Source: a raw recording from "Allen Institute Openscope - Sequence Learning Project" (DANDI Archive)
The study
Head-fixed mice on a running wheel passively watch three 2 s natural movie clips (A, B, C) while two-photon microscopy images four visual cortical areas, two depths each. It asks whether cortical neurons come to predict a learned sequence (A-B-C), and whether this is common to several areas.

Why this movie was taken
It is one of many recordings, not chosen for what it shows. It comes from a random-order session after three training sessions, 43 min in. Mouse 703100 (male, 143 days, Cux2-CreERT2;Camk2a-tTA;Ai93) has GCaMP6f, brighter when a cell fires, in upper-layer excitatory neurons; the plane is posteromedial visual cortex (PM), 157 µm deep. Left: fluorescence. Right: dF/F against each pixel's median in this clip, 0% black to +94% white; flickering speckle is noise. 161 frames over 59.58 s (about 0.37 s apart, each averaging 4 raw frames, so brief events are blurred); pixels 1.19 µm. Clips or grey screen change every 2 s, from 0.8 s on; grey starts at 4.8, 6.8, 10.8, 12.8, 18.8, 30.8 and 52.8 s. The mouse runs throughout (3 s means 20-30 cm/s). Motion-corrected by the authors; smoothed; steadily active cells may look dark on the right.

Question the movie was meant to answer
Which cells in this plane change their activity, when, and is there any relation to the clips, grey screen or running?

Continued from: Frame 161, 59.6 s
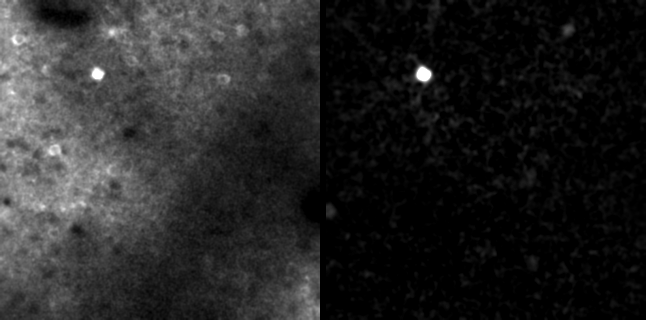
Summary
Layer 2/3 pyramidal neurons in PM receive visual input and recurrent excitation, while local inhibition probably keeps their firing sparse. GCaMP6f reports their spikes as slower calcium signals. Throughout this minute, firing passed between small groups of neurons, with near-silence at times (17.9, 40.2 and 53.6 s), and the order repeated whenever the same clip returned.

Clip C recruited the neuron below and to one side of the vascular gap (33.5, 35.4, 49.5, 57.3 and 59.2 s), sometimes an edge neuron whose dendrites filled (26.1, 49.9 and 51.8 s), then a dim-band and a far-side cell. Clip A ended with a two-lobed structure at all six showings (2.6 to 46.5 s). An upper far-side neuron fired as each of nine B clips ended. One soma directly below the gap rose 0.2-0.7 s into four of five continuous grey periods and only weakly in the last. Another filled its dendrites at 31.3 s and rose more weakly in three earlier greys.

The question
The movie answers much of this. It shows which neurons change and when, and the stimulus record ties many of them to clip content. Activity patterns were more alike between showings of the same item (mean correlation 0.28) than between different items (-0.05; shuffled labels, p < 0.001). The gap neuron fired in eight of nine C showings, once only moderately (51.4 s) and not at all at 24.8 s, and hardly in any other item. The grey relation is clear for one neuron but not perfectly reliable. Steady running cannot account for clip-timed changes, and clip locking also appears in a PM recording from a stationary mouse and in this mouse before training. Running's effect on response size is untested; across higher visual areas its sign varies (PMC8967903). Late-A and late-B cells fired whatever came next, so they look like scene responses. Too few sequences occur here to test learned prediction.

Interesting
1. The gap soma saturates at 49.5 and 59.6 s, but its dendrites stand out only at 49.5 s. In layer 2/3 slices, back-propagating spikes fail to raise calcium in some branches (PMC8979587), and inhibition or spike pattern might vary this from burst to burst. I am moderately sure the visibility differs but unsure why, because the soma is clipped and the plane is thin. Fast volumetric imaging with targeted recording could test this.

2. Timing repeats but strength does not: the gap neuron skips the C at 24.8 s, and the edge neuron bursts in some Cs and hardly responds at 33.9 s. V1 movie responses show fixed timing with variable gain across weeks (PMC8397750). I am confident of the pattern, not its cause. Eye tracking and pupil size with many more repeats could separate gaze from state.

3. Some ring-shaped somata stay bright in raw fluorescence but dark in dF/F at 0.0, 37.2 and 59.6 s, while the gap neuron rises from a faint baseline. They may express more sensor, fire steadily or hold higher resting calcium. I am confident of the contrast, not its cause. A calcium-independent co-label and cell-attached recordings could distinguish these.

